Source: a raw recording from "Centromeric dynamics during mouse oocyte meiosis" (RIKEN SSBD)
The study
A set of confocal time-lapses on SUMO, PIAS ligases, Sgo2 and PP2A at centromeres, and on centromeric cohesion, in mouse oocyte meiosis.

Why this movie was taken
It is one of several recordings of oocytes expressing dominant-negative PIAS tethered to kinetochores through CENP-C. Here the linker is, by its name, a cleavable Rec8 fragment (Rec8f); sister recordings use a version named non-cleavable (nc). Left panel, fluorescence: green is mNeonGreen on the fusion, magenta is H2B-mCherry (chromosomes), shown as a maximum projection of 10 planes 2.6 µm apart, so depth is lost. Right panel: transmitted light, middle plane only. Field 30 µm, 0.119 µm per pixel; 147 frames about 6.02 min apart, 0 to 879 min. The stage at the first frame is not recorded, and no treatment time is given. Whole-field jumps are probably the microscope re-centring. Images are smoothed, gamma 0.8, with fixed contrast per channel, so a weak channel may show mostly background; bleaching is uncorrected. One frame is missing and black. Nobody chose this recording for what it shows; it may be uneventful.

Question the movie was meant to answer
Probably, how do the tethered fusion and the chromosomes behave over time when the linker is the cleavable form?

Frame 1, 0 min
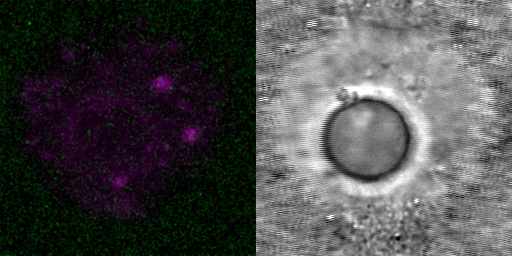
This is a fully grown-looking mouse oocyte in prophase I, with its germinal vesicle intact; whether it is still arrested or has begun to resume meiosis cannot be told yet. The large smooth sphere in transmitted light, about 10 µm across, is the nucleolus, and faint H2B-mCherry fills a nucleus roughly 20-25 µm wide around it. The chromosomes are uncondensed: H2B is diffuse apart from three brighter patches, probably clusters of pericentromeric heterochromatin, and a weak rim around the nucleolus. Such a rim suggests the surrounded-nucleolus state of mature germinal vesicles, though the signal is faint.

Normally, CDK1 activation breaks down the nuclear envelope, bivalents condense and a spindle aligns them. At anaphase I, separase cleaves Rec8 cohesin along the arms, separating homologues, while Sgo2-PP2A protects centromeric Rec8 so that sister chromatids stay paired until meiosis II. PIAS ligases attach SUMO to target proteins, and the study asks how this affects centromeres.

Here CENP-C should anchor dominant-negative PIAS at kinetochores, where it probably competes with endogenous ligase. If the Rec8 linker works as its name suggests, active separase would cut it and release whatever lies beyond the cut, limiting the block to before anaphase I. For now, mNeonGreen shows no kinetochore foci. The nucleus is darker than the cytoplasm, at about half its level, so the fusion is probably already made but kept out by the intact envelope, although cytoplasmic autofluorescence could contribute.

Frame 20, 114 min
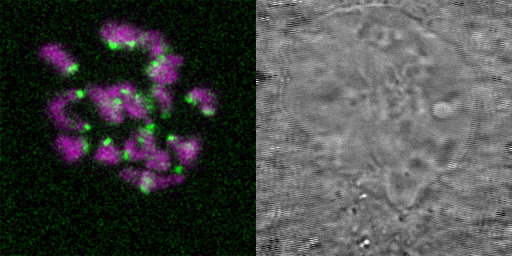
The oocyte has left prophase: its nuclear envelope has lost its barrier, its nucleolus has dissolved and diffuse chromatin has condensed into bivalents. The nucleolus stayed round through 72 min, was a small, ragged remnant by 78 min as H2B gathered into thick masses, and is gone by 84-90 min. mNeonGreen was held out of the nucleus through 72 min, begins to fill it at 78 min and is even with the cytoplasm by 84 min, so the envelope probably became permeable at about 75-84 min, presumably under rising CDK1 activity. A faint, puckered outline still surrounds the chromosome region at 114 min; it is probably a remnant of that envelope.

The fusion loads on kinetochores as soon as it can reach them: weak mNeonGreen foci appear at 84 min, are clear at 90 min and bright by 102-114 min. Entry from a cytoplasmic pool is the simplest explanation, although CDK1-enhanced CENP-C binding could add to it. One curved bivalent carries a focus at each end, as expected for homologues with near-terminal centromeres held together by arm cohesion. Chromosomes remain scattered over about 20 µm, with no alignment. Linker cleavage is untested, since anaphase has not begun.

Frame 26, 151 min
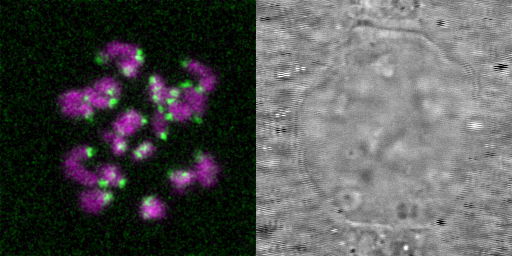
The oocyte is resolving its condensed chromatin into separate bivalents, but has not yet gathered them on a spindle. Chromosomes that overlapped in the middle at 114 min, and were still crowded there at 126-138 min, now sit as discrete compact bodies with wider gaps, some still clustered. Continued condensin-driven compaction and early microtubule pushing could both contribute; neither is labelled, and projection could exaggerate the gaps. The set still spans about 20 µm, with no belt or plate.

CENP-C keeps the fusion at kinetochores, where foci have stayed bright and punctate on most bivalents. The curved bivalent still carries a focus near each end, so its homologues remain linked and the linker has probably not met active separase.

The puckered boundary has become rounder yet persists, still excluding granular cytoplasm more than an hour after mNeonGreen crossed it. It is therefore probably an already permeable remnant of the envelope that holds back organelles but not soluble protein.

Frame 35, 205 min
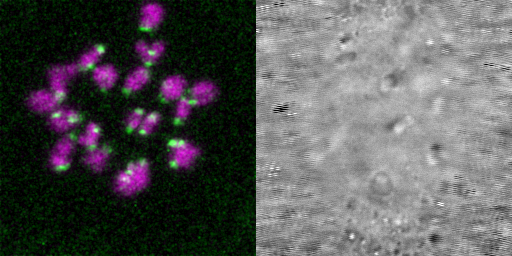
The oocyte has lost the boundary around its nuclear space and entered early prometaphase, with bivalents spreading outward rather than aligning. The outline fades by 157 min, leaves only traces at 169 min and is gone by 181 min, as granular cytoplasm moves into its former margin. This dates the dispersal of the envelope remnants, about 100 min after the nucleus first let mNeonGreen in.

Bivalents that were clustered now sit apart in a loose, irregular ring around a sparse centre, with two small ones inside and one outlier; the set has widened slightly, to about 22 µm. In other mouse oocytes, microtubules first form an apolar ball and chromosomes move along its surface toward the rim of the future equator, forming a prometaphase belt (PMC12457643). That probably operates here, and many peripheral bivalents do turn their kinetochore foci inward, though not all, and microtubules are unlabelled.

The fusion remains on kinetochores, with foci only about a tenth fainter than at 163 min. Several bivalents still show foci at opposite ends or paired on one side, so homologues appear joined; separase cleavage remains untested.

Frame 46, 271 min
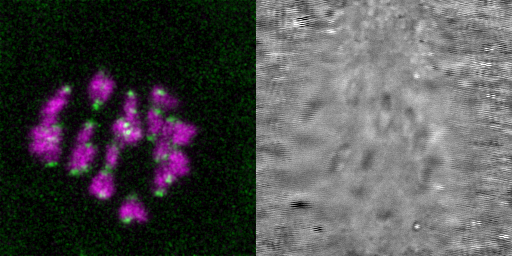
The oocyte has moved from outward spreading to gathering and reorienting its bivalents, though it has not yet formed a metaphase plate. The outlier joins the group by about 241 min, and the set narrows from about 22 to 18-20 µm as the loose ring breaks into roughly parallel rows.

Several bivalents become slender rods with kinetochore foci at opposite ends, many of them sharing a similar direction from 229 min onward. The microtubule mass is probably gaining a spindle axis and pulling homologous kinetochores apart, with arm cohesion resisting. Neighbours keep changing and one very long rod at 247-259 min is not held at 271 min, so attachments are probably still labile; overlap or tilt could also explain that rod. Rounder bivalents may be seen end-on or not yet bioriented.

Foci persist on kinetochores but have dimmed by about a fifth since 205 min. The loss is gradual and comes while homologues are still joined, so bleaching or turnover of the fusion is likelier than linker cleavage, which remains untested.

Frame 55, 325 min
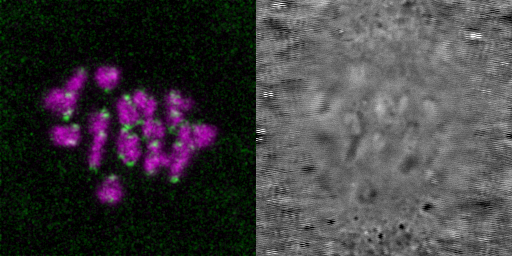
The oocyte remains in prometaphase: its bivalents draw into a looser belt-like group but do not yet hold a plate. By 301-307 min they have filled the sparse centre, and the group is about 14 µm deep by 20-21 µm wide. It then loosens to about 16-17 µm as single bivalents sit apart at its edges by 325 min, so congression is reversible.

One slender bivalent keeps a focus near each end and nearly the same orientation from 289 min onward, pointing across the group's long axis. It is probably bioriented along an emerging spindle axis, held under tension by arm cohesion. Many neighbours still shift, turn or overlap, which suggests attachments are still being corrected, though tilt in the projection also contributes.

CENP-C keeps the fusion on kinetochores, but the foci go on fading slowly, to about three-fifths of their brightness at 163 min. Homologues show no coordinated separation, so this slow decline, probably bleaching or turnover, says nothing about linker cleavage.

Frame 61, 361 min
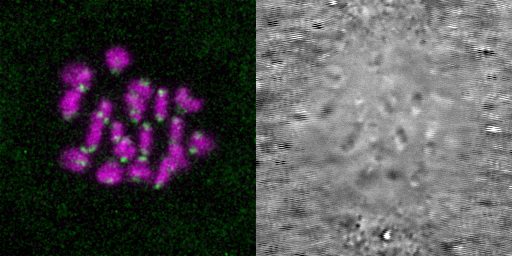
The oocyte remains in prometaphase: more of its bivalents are being pulled into line with a common axis, but they still do not share an equator. The crowded centre of 325-337 min opens, and by 361 min several slender rods lie almost parallel with kinetochore foci at opposite ends. They sit staggered, one beyond another along that axis, so biorientation is probably outpacing congression.

Peripheral bivalents move in both directions. One outlier joins the group's edge by about 343 min, while another drifts out from 349 min with its foci still facing inward. Unbalanced or unstable attachments could do this, with microtubule pushing on the arms perhaps helping. The group narrows slightly to about 18 µm but stays 16-17 µm deep.

About 17-20 bodies can be resolved, near the 20 bivalents expected in mouse, though overlap limits the count. Homologues thus appear still joined, and the fusion stays on kinetochores; linker cleavage remains untested. The slender bivalent followed earlier shortens and overlaps neighbours at 337-349 min, so its steady biorientation is less certain.

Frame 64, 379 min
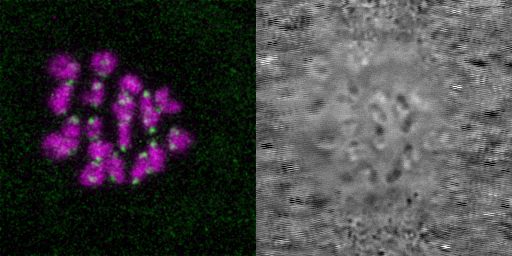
The oocyte remains in prometaphase, still exchanging bivalents within a roughly aligned group rather than settling them on an equator. At 367 min several slender rods stand side by side in the middle. By 373 min a gap opens between the central rods and a lower cluster, and at 379 min some bivalents lie end to end in a column. Most rods keep the same axis while changing neighbours, so the spindle axis is probably stable while attachments or positions along it are not. The group stays about 18 by 16 µm.

The drifting outlier goes no farther and comes more level with its neighbours. CENP-C-bound foci point inward from it, one protruding beyond the chromatin at 373 min, which suggests inward pulling. At 379 min those foci lie over the chromatin, so it may have turned or relaxed.

Several rods still carry opposite foci, giving no sign of homologue separation or release of the fusion. Linker cleavage remains untested.

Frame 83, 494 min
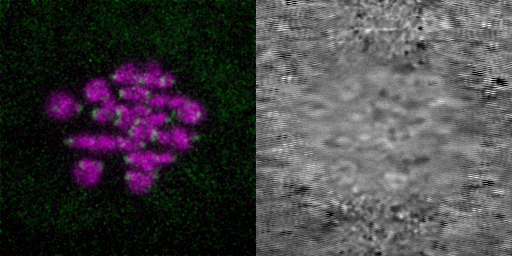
The oocyte's spindle probably turns through most of a right angle in the plane of view, carrying its bivalents, which do not yet appear as an edge-on plate. Through 433 min the slender rods drift only slightly from the axis they had at 379 min. They tilt by 458 min, lie oblique by 476 min and are roughly perpendicular to their former direction by 494 min. Peripheral bivalents shift in the same sense, which favours rotation of one linked assembly over separate reorientations. Cortical actin or unequal microtubule pushing could drive it, but neither is labelled.

Many rods stay nearly parallel but staggered along the new axis, and several rounder bivalents remain at the edges. The group is still about 18-19 by 15-16 µm, so biorientation seems to continue ahead of congression, although a plate tilted toward the viewer would also look spread out in the projection.

The fusion remains at kinetochores, but its foci fade gradually by about a third over this interval, without a step. Oocytes carrying the non-cleavable linker fade in a similar way during prometaphase, so bleaching or turnover explains this better than cleavage, and homologues show no coordinated separation.

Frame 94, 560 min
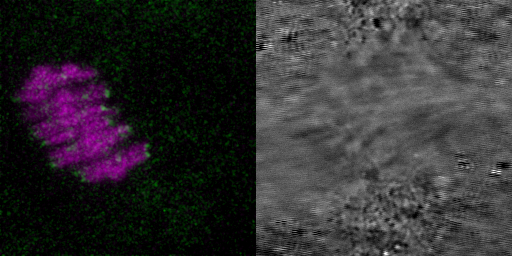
The oocyte has brought its bivalents into a thick, slightly ragged metaphase I-like plate, now seen nearly edge-on. Most bivalents bunch along one belt by 530-536 min, while two rounder ones on one side and a small pair at the top lag behind. The rounder two come together by 536 min, and by 560 min all have joined the group. It shrinks from about 18 by 15 µm to roughly 15 by 9-10 µm, fastest after 536 min. The late joining of stragglers shows real congression, but the spindle turning into the plane of view could add to the narrowing.

Kinetochores increasingly face outward, with CENP-C-bound foci on both plate faces, clearest on one. This fits homologues being pulled toward opposite poles while arm cohesion holds them together. Transmitted light shows fine streaks parallel to the rods in a granule-poor zone from about 518 min, probably spindle fibres; both tilt slightly further.

The plate shifts sideways between 548 and 560 min, perhaps through early spindle migration or re-centring. Foci persist but keep fading, by about a quarter more since 494 min, in line with the earlier slow decline. Homologues have not separated, so linker cleavage remains untested.

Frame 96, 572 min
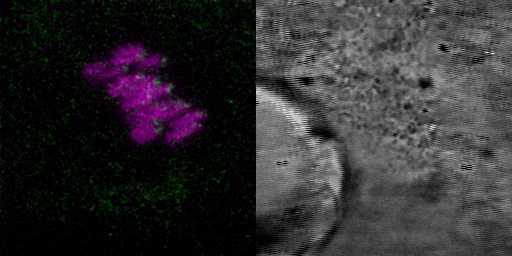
The oocyte has entered anaphase I: by 566 min its single plate has split into two ragged chromosome sets at least 18 µm apart, centre to centre, less than one imaging interval after they shared a belt; one set is cut by the edge of view. Separase has therefore probably cut arm Rec8, freeing homologues already under tension; the speed suggests that spindle elongation adds to kinetochore pulling. A few chromosomes trail on the inner sides.

At 572 min only one set is in view, probably after re-centring, and its kinetochore foci mostly face away from the smooth, rounded profile that now appears nearby. This profile may be the emerging first polar body or another cortical border; without the sibling set, extrusion is unconfirmed.

The linker has now probably met active separase. CENP-C-linked foci dim sharply in both sets at 566 min, to about three-fifths of their level just before, yet several remain visible at 572 min. An oocyte with the non-cleavable linker dims just as abruptly at its own anaphase, so moving or tilted chromosomes explain the dip at least as well as cleavage. The fusion's name places mNeonGreen beside PIAS, beyond the Rec8 linker from CENP-C; if so, the surviving foci mean that cleavage or release is incomplete here.

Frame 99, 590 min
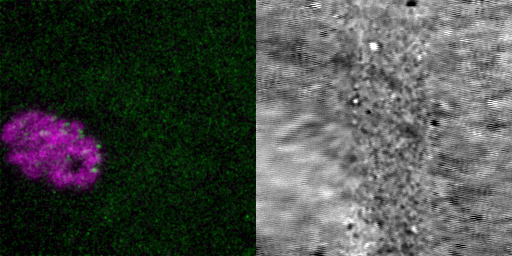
The oocyte is drawing this anaphase set together in late anaphase to telophase I. The staggered rods, still separable at 572-578 min, merge into a rounded mass by 590 min. The set shortens from about 16 to 12-13 µm, with a small chromatin-poor gap near one end. Kinetochores converging on a pole while arms pack together would produce this, although tilt could exaggerate it.

Kinetochores still lead: CENP-C-bound foci line the face toward granular cytoplasm, some protruding past the chromatin. This probably is the set the oocyte retains, with its sibling and any polar body out of view. The smooth profile leaves view by 584 min, so extrusion remains unconfirmed.

The foci remain at least 24 min after homologues parted, so the fluorescent part is retained. The diffuse mNeonGreen rise cannot be read as release, because more cytoplasm has entered view. No chromatid scatters, but sister cohesion cannot be judged within this mass.

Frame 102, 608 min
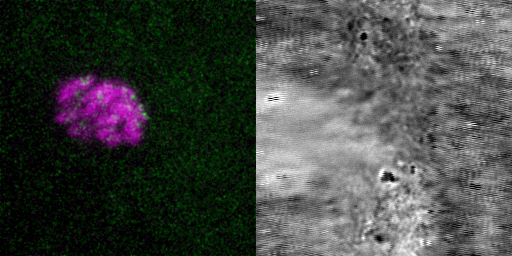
The oocyte keeps its retained chromosome set packed in a telophase I-like mass instead of decondensing it into a nucleus. The set tightens only modestly, from about 12-13 to 11-12 µm along its length, as the chromatin-poor gap near one end becomes a narrow cleft. H2B stays dense, with thick lobes still partly separable at 608 min, consistent with chromosomes going straight to meiosis II without an interphase nucleus. CDK1 reactivation would explain this, but it is not reported here.

The mass shifts several micrometres; recentring may explain this, so it is not clear poleward movement. A smooth, granule-poor zone covers its inner side, with streaks fanning across the chromatin at 602 min. These may be spindle fibres, but neither cytokinesis nor a polar body is visible.

CENP-C-linked foci persist at least 42 min after homologues parted, mainly on the outer face and about as bright as just before anaphase, so the dip at 566 min was brief. Uncut or protected linker, or newly loaded fusion, could account for them; mNeonGreen alone cannot tell which. Sister pairing remains unresolved.

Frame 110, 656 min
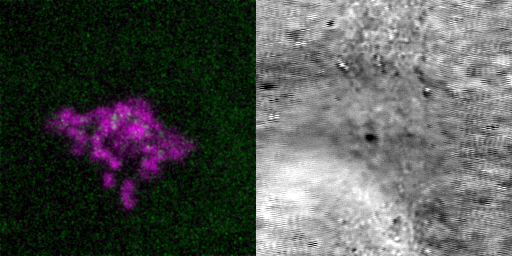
The oocyte is unpacking its telophase I mass into separate condensed chromosomes, probably entering prometaphase II directly. The set stays compact through 614 min, becomes lobed at 626-632 min, then breaks up fastest between 638 and 650 min, spreading from about 11 by 8.5 µm to roughly 18 by 14 µm by 656 min. With no interphase-like decondensation, rising CDK1 activity and a reorganising spindle probably drive this, as in other mouse oocytes; neither is labelled.

A short rod leaves the group by 650 min, and by 656 min two small bodies lie on the side toward the smooth, granule-poor zone. They could be dyads pushed out by microtubules or single chromatids whose centromeric cohesion has failed. Scattering alone does not show premature sister separation.

CENP-C still holds the fusion at kinetochores: foci sharpen at 614-626 min, about an hour after homologues parted, so earlier indistinctness was not lasting loss. They weaken at 656 min, when H2B also blurs, so focus or depth is likelier than release. The smooth zone gains a curved border from 626 min, but spindle and polar body cannot be distinguished.

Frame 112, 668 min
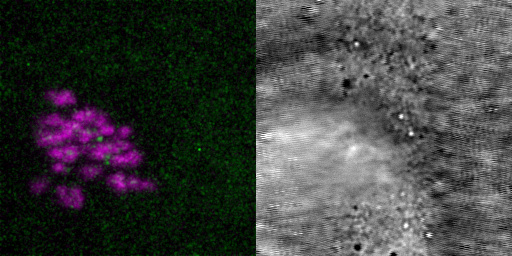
The oocyte is resolving its retained set into discrete condensed chromosomes, with early reorganisation on a probable meiosis II spindle but no plate. The spread narrows from about 18 to 14-15 µm across as gaps open inside it, and by 668 min many bodies are short rods sharing a rough direction. Microtubule pulling and sorting would do this, though tilt could exaggerate it.

The smooth zone now underlies much of the set and shows faint streaks, favouring spindle over polar body for this part.

At 662 min a rod and a faint edge signal lie several micrometres away; by 668 min neither remains there. They could be stray chromosomes or part of the sibling set, and whether the rod rejoined is unclear. With overlap still limiting the count, sister separation remains undecided.

Some CENP-C-linked foci sharpen again about 100 min after homologues parted, including two close together, possibly sisters of one dyad. This weakens full release at 656 min, but many other foci are faint.

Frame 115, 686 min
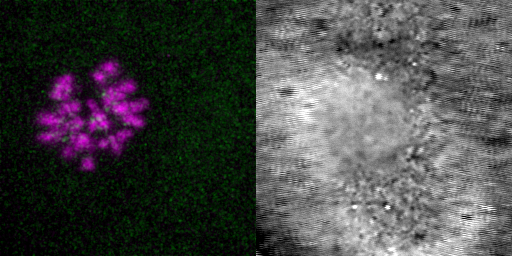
The oocyte is reorganising its retained chromosomes from a roughly parallel array into a rosette, still without an edge-on plate. At 674 min the set is crowded and some rods keep their shared direction. By 680 min a gap divides it into two upright groups and a lower one, and by 686 min short rods radiate around one central cluster. The set becomes slightly more compact, about 13 µm across.

Microtubules probably hold kinetochores inward while pushing arms outward in prometaphase II. Faint CENP-C-linked foci lie in the central gap at 680 min and on several inner chromosome ends at 686 min, though not all. A spindle turning end-on, or a poorly bipolar one, could also give this pattern. The granule-poor zone is now rounder and surrounds the set, its streaks less evident, which fits a tilted spindle.

Foci persist two hours after homologues parted, but weakly. No chromatid visibly leaves the group, and overlap still prevents telling paired dyads from single sisters.

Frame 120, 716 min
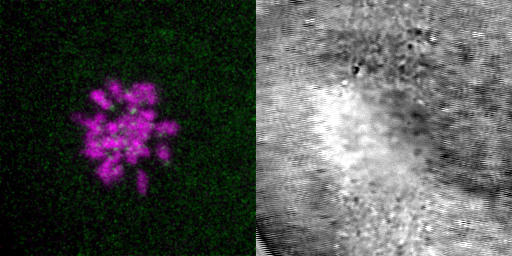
The oocyte is still in probable prometaphase II: its chromosomes fill the spindle centre, but some then move out at the edge instead of joining a plate. The rosette opens on one side at 692 min, closes by 698 min, and becomes an evenly spaced array about 12 µm across by 704 min. The middle then packs more tightly, so the 686 min rosette was a passing arrangement.

A short rod at the edge at 704 min sits clear of the group by 710 min and stays out at 716 min, when a second small body is also separate, with a faint focus on its outer side. These could be dyads with unstable attachments, pushed outward by microtubules, or single chromatids after loss of centromeric cohesion; size and one weak focus cannot decide.

CENP-C-linked foci persist, mostly within the group, about 150 min after homologues parted. The granule-poor zone becomes oblique and elongated, perhaps because the spindle is turning, but no edge-on plate appears.

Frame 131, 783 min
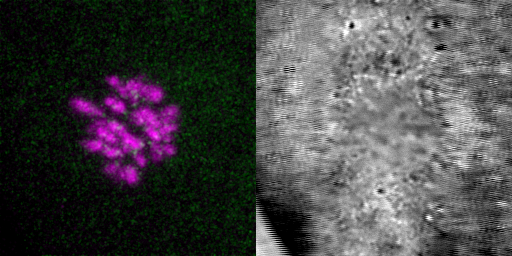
The oocyte keeps its retained chromosomes moving on a probable meiosis II spindle, first spreading them into an open array and then turning them onto a shared axis. The two outlying bodies rejoin the group by 728 min, which favours unstable attachments over permanent detachment. The set then opens to about 12 by 15 µm at 759 min within a rounded granule-poor zone, as if a loose plate or prometaphase array were seen nearly along the spindle axis. A small body at the edge stands clear at 747-759 min, fades at 771 min and is no longer separate by 783 min.

The array tightens again, and by 783 min many rods lie obliquely parallel on either side of a narrow gap. Spindle tilting or reorientation of individual chromosomes could do this; no compact plate forms.

At its most open, the array resolves very roughly 20-25 bodies, nearer 20 paired dyads than 40 single sisters, though overlap could hide separated ones. CENP-C-linked foci remain faintly visible over three and a half hours after homologues parted, so the fluorescent part is still not fully released.

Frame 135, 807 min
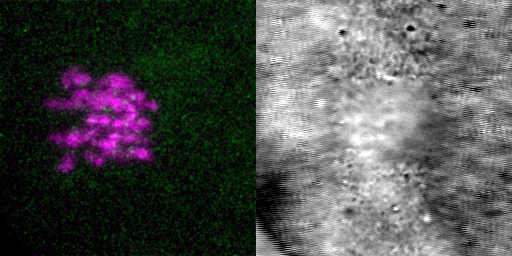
The oocyte still holds its retained chromosomes in a prometaphase II-like array, and its probable spindle turns their shared axis without gathering them on an equator. The rods keep their oblique direction through 795 min. They swing by roughly 15° by 801 min and 25° by 807 min, when they lie nearly parallel but staggered, with streaks in the granule-poor zone running the same way. This favours rotation of a linked spindle over independent reorientation. The array remains about 13 by 12 µm, so alignment still seems to outpace congression.

The array also loosens at one side: a small ring-like cluster pulls partly clear at 801 min and stays at the edge, where another small body also lies apart. These may be unstably attached dyads or separated sisters; overlap prevents a decision.

CENP-C-linked foci are clearest inside the group at 801 min and faint at 807 min, so some fluorescent fusion persists four hours after homologues parted. A separate H2B patch about 10 µm away at 801 min is out of view by 807 min; it may be the sibling set, but polar-body identity is unconfirmed.

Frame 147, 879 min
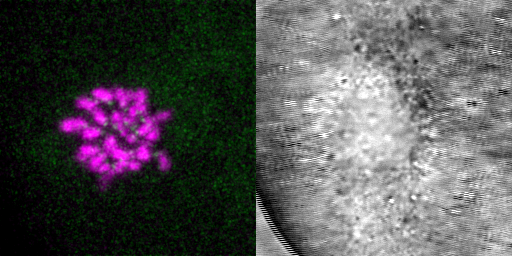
The oocyte has probably turned its meiosis II spindle toward the viewer and settled its chromosomes into a loose, plate-like array. Parallel rods still dominate at 819 min. They crowd at 831 min, open through 843 min, and from 855 min form a roughly radial array about 12-13 µm across that largely holds its layout to the end. Short rods point arms outward with kinetochore foci mostly at inner ends, and the streaks in the granule-poor zone give way to a rounded, speckled area, as expected for fibres seen end-on. Depth is lost, so a prometaphase rosette remains possible.

The ring-like cluster rejoins the group. A thin, faint rod juts several micrometres out of the opposite side at 819-825 min and draws back by 831-837 min, so at least one attachment was still unstable. Small rods still sit at the edge at the end. Roughly 25 bodies resolve; the smaller ones could be tilted dyads or single sisters, so sister cohesion stays undecided.

No anaphase II follows, consistent with the metaphase II arrest of unfertilised oocytes. CENP-C-linked foci persist over five hours after homologues parted, at a steady level, so some fusion stays bound or is replaced. If mNeonGreen lies beside PIAS, as the name suggests, some PIAS is still there too.

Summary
Meiosis I should separate homologues when separase cuts arm Rec8, while protected centromeric Rec8 keeps sisters paired. The oocyte starts in prophase I (0 min), with the fusion apparently held out of the nucleus. Its nuclear envelope becomes permeable at about 75-84 min as the nucleolus dissolves, and the fusion loads on kinetochores at once (84-114 min) while bivalents condense. The visible remnant of the nuclear boundary disperses by 181 min. Bivalents spread into a loose ring (205 min), then many stretch along a shared axis with foci at opposite ends, probably bioriented, yet appear staggered for hours (325 min). The whole array rotates at about 451-512 min and forms an edge-on plate by 560 min. Homologues part by 566 min, about eight hours after permeabilisation. One set, probably the retained one (572 min), packs together without decondensing, then separates into condensed chromosomes from 632-656 min. These reorganise on a probable meiosis II spindle (668 min), with transient outliers, and form a loose radial array by 855-879 min. No anaphase II follows. Polar body extrusion is unconfirmed.

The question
The movie answers partly. Chromosome behaviour is clear: homologues stay joined until 560 min, part by 566 min, and the retained set reaches a meiosis II-like array (879 min). The fusion's kinetochore foci are brightest at about 130-165 min, then fade steadily to about 60% by 325 min and 30% by 560 min, long before homologues part. They dip at 566 min, recover by 590-626 min, and hold a low, steady level from 686 to 879 min. Sister recordings with the non-cleavable linker also fade during prometaphase, and the one that divides shows the same dip at anaphase and lasting foci. Neither the fading nor the dip therefore shows cleavage. The construct's name places mNeonGreen beside PIAS, so full cleavage should have removed the signal; its persistence suggests protected or uncut linker, or reloading of new fusion. Complete loss of the tag at anaphase is excluded. PIAS is not seen separately and sister cohesion is unresolved.

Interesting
1. Stretched, probably bioriented bivalents appear about five hours before a recognisable plate (229-536 min), and anaphase follows that plate within about half an hour. Congression may be slow, but a plate tilted toward the viewer until the spindle turned would look similar. Two of three sister oocytes that reached anaphase, one with each linker, also entered it from a loose array, so the cause is probably not linker cleavage. Moderate confidence in the sequence, low in the cause. Test: 3D tracking of kinetochores with tubulin and Mad2, in control and PIAS-mutant fusions.

2. The bivalent array turns through about a right angle, mostly at 451-512 min, before the edge-on plate appears. Cortical actin or uneven spindle forces could drive it. Fairly confident the assembly rotates, since bivalents turn together; the driver is a guess. Test: image spindle and actin in 3D, then acutely inhibit actin.

3. Small chromosomes repeatedly leave and rejoin the meiosis II group (704-728 and 819-837 min), and others lie at its edge. Unstable dyad attachments are likelier, but weakened centromeric cohesion could yield single sisters. Low confidence. Test: chromosome spreads with kinetochore counts, centromeric Rec8 and Sgo2 staining, and cold-stable microtubules, comparing both linkers.

